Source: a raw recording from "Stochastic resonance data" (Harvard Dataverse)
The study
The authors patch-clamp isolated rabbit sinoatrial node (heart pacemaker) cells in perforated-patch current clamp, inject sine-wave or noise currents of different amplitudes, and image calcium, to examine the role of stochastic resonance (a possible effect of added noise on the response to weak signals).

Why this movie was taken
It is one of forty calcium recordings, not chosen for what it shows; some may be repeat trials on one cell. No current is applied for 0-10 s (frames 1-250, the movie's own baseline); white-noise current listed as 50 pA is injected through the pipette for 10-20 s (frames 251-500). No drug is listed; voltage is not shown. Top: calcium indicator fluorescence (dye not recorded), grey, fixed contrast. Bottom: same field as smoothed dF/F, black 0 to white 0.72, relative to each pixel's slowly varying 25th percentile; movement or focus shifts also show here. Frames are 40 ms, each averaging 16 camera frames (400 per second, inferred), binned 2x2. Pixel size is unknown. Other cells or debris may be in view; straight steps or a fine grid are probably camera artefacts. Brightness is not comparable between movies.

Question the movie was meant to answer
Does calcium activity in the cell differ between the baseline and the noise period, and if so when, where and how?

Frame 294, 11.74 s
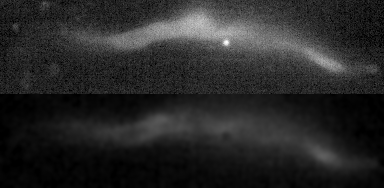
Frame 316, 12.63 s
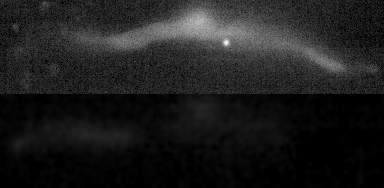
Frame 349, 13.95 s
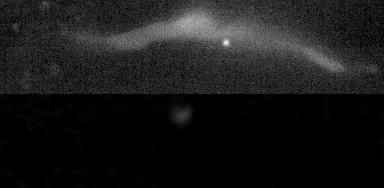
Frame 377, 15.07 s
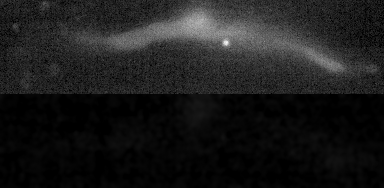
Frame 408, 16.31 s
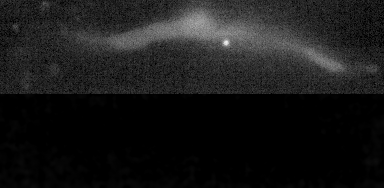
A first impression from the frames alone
The two ends of one cell alternate strong and weak calcium responses, out of phase, during fast firing. Seen: during the decay at 11.98 s calcium is high in the particle-side arm and inner opposite arm while the outer opposite arm is nearly dark. At 12.55 s, one beat later, the outer opposite arm is brightest and the outer particle-side arm is nearly dark. The notes followed the outer opposite arm alternating from 11.22 to 15.59 s and again from 18.08 to 19.84 s, while the middle changed little. Known: short cycles can produce calcium alternans through incomplete store refilling or ryanodine-receptor recovery, and discordant subcellular alternans is described in other heart cells. Inference: noise shortened the cycle enough to reveal regional recovery differences. Because the ends partly cancel, a cell-average trace would hide this. Uneven intervals and movement weaken the reading.

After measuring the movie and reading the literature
Pacemaker cell's two ends briefly alternate in opposition
In one recording of a rabbit heart pacemaker cell (or possibly two joined cells), the two ends' calcium responses changed in opposite directions on 6 consecutive beat-to-beat steps during noise-driven firing, then in the same direction on the remaining 8.

This rabbit pacemaker cell fired slowly at rest, with at least 1.36 s between full beats, and its ends responded similarly each time. With noise current it fired mostly every 0.5-0.7 s at first and the ends diverged. Over the beats at frames 250-327 the outer left arm gave 2.57, 2.18, 2.56, 1.85, 2.54, 1.94, while the outer right arm gave 1.49, 1.76, 1.03, 1.98, 0.83, 1.70; the middle hardly changed. In all, the ends changed in opposite directions on the first 6 of 14 beat-to-beat steps and in the same direction on the last 8. The opposition is unlikely under shuffled order, even searching all windows or segment pairs.

The pattern reverses near x = 125, within the left arm, and is largest in the right arm. Frame averaging did not create it, since whole-transient area shows it as well as peak. Widefield projection mixes neighbouring light and should blur opposition, not make it. The excerpt was chosen after the fact, which the scanned permutation addresses within this movie only. Movement is unlikely because the pattern persists late in the decay, but arm position at peak does differ between beats, and axial motion and focus were not tracked.

Several results go against the first reading. After frame 330 the arms are not opposed. The left arm alone is not significant in the early run (p = 0.068), and its 15-beat zigzag depends on a small premature beat (p = 0.70 without it). The whole-cell average alternates too.

The cause is untested: voltage, store calcium and regular pacing are missing. Interval alone fails, since two successive beats after 0.60 s have opposite patterns. A region's previous response predicts better, but cross-validated support is weak (0.13 and 0.07). Local release memory is my preferred reading at about 60%. Local releases before the beat could contribute, and my test of them was compromised by the preceding beat's tail. One cell or two joined cells is also unsettled.

None of 5 other recordings repeats it clearly. 610 hints at an end-versus-middle version without noise (p = 0.034, uncorrected); 597 fires as fast and lacks it; 604 lacks it; 587 and 590 have too few beats. So neither noise nor a short interval is sufficient.

The source text read does not discuss alternans. Out-of-phase regions within atrial cells are known, as are theory and transient discordance under varying cycle length in tissue. What remains new is one brief sinoatrial example.

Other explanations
1. Movement or focus: about 8%. For: the cell contracts on each beat and arm position near peak differs between beat types; axial shift and focus not tracked. Against: persists late in the decay; wider bands unchanged; long-interval beats also move without alternation.
2. Interval restitution alone: about 5%. For: the premature beat is small everywhere (LO 0.96, RO 0.77). Against: equal 0.60 s intervals, opposite patterns; late LO is stronger after the shorter interval (0.56 v 0.68-0.88 s).
3. Noise-shaped action potentials plus chance irregularity: about 15%. For: voltage not shown, each beat sees different noise, the run is short, 597 and 604 lack it. Against: a shared voltage alone should not push the ends in opposite directions; the permutation tests allow for window and segment choice.
4. Local releases before the beat emptying one region: about 12%. For: such releases occur in this cell (frames 278-280; 1.6 and 16.5 s). Not cleanly tested: my pre-beat window overlaps the previous beat's tail at short intervals (RO 1.05 before frame 309), so it cannot exclude this.
5. Two coupled cells: not excluded (notch near x = 208). The sign change at x = 125 lies within the left arm, so regional differences would still be needed within one piece.

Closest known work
Nearest opened: PMC9855423 (passages). It states that atrial calcium alternans has longitudinal and transverse gradients and subcellular regions that alternate out of phase. Same: opposed regions along one cell. Differs: paced atrial myocytes at constant rate. 
PMC10209431 (passages opened): calls out-of-phase subcellular alternans rare (none in its 32 rabbit atrial cells), citing Kockskamper & Blatter 2002; that original, PMC2290652, could not be opened. 
PMC7561267 (passages opened): theory of concordant and discordant subcellular patterns in ventricular models. 
PMC3390356 (passages opened): varying cycle length gives transient discordant then concordant alternans in tissue; cites Aistrup 2009 for the subcellular case. 
PMC3695077 and PMC6277479 (sinoatrial; keyword queries, no match for alternans). 
Left as new: only a single sinoatrial example, at irregular noise-driven intervals, turning from opposed to in phase. Ten searches found no sinoatrial precedent; that is limited evidence of absence.

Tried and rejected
Opposed alternation to frame 496: rejected, in phase on the last 8 of 8 steps. Cell average hides it: rejected. Interval-only model: rejected. Movement: unlikely, not fully excluded. Noise as a requirement: not established. Pre-beat local release: test compromised by the previous beat's tail. First bead centroid was contaminated by cell light; the second jumps to cell pixels on bright frames (5-7 px values), so only its late values are used. A check failed on a syntax error and was rerun as a check.

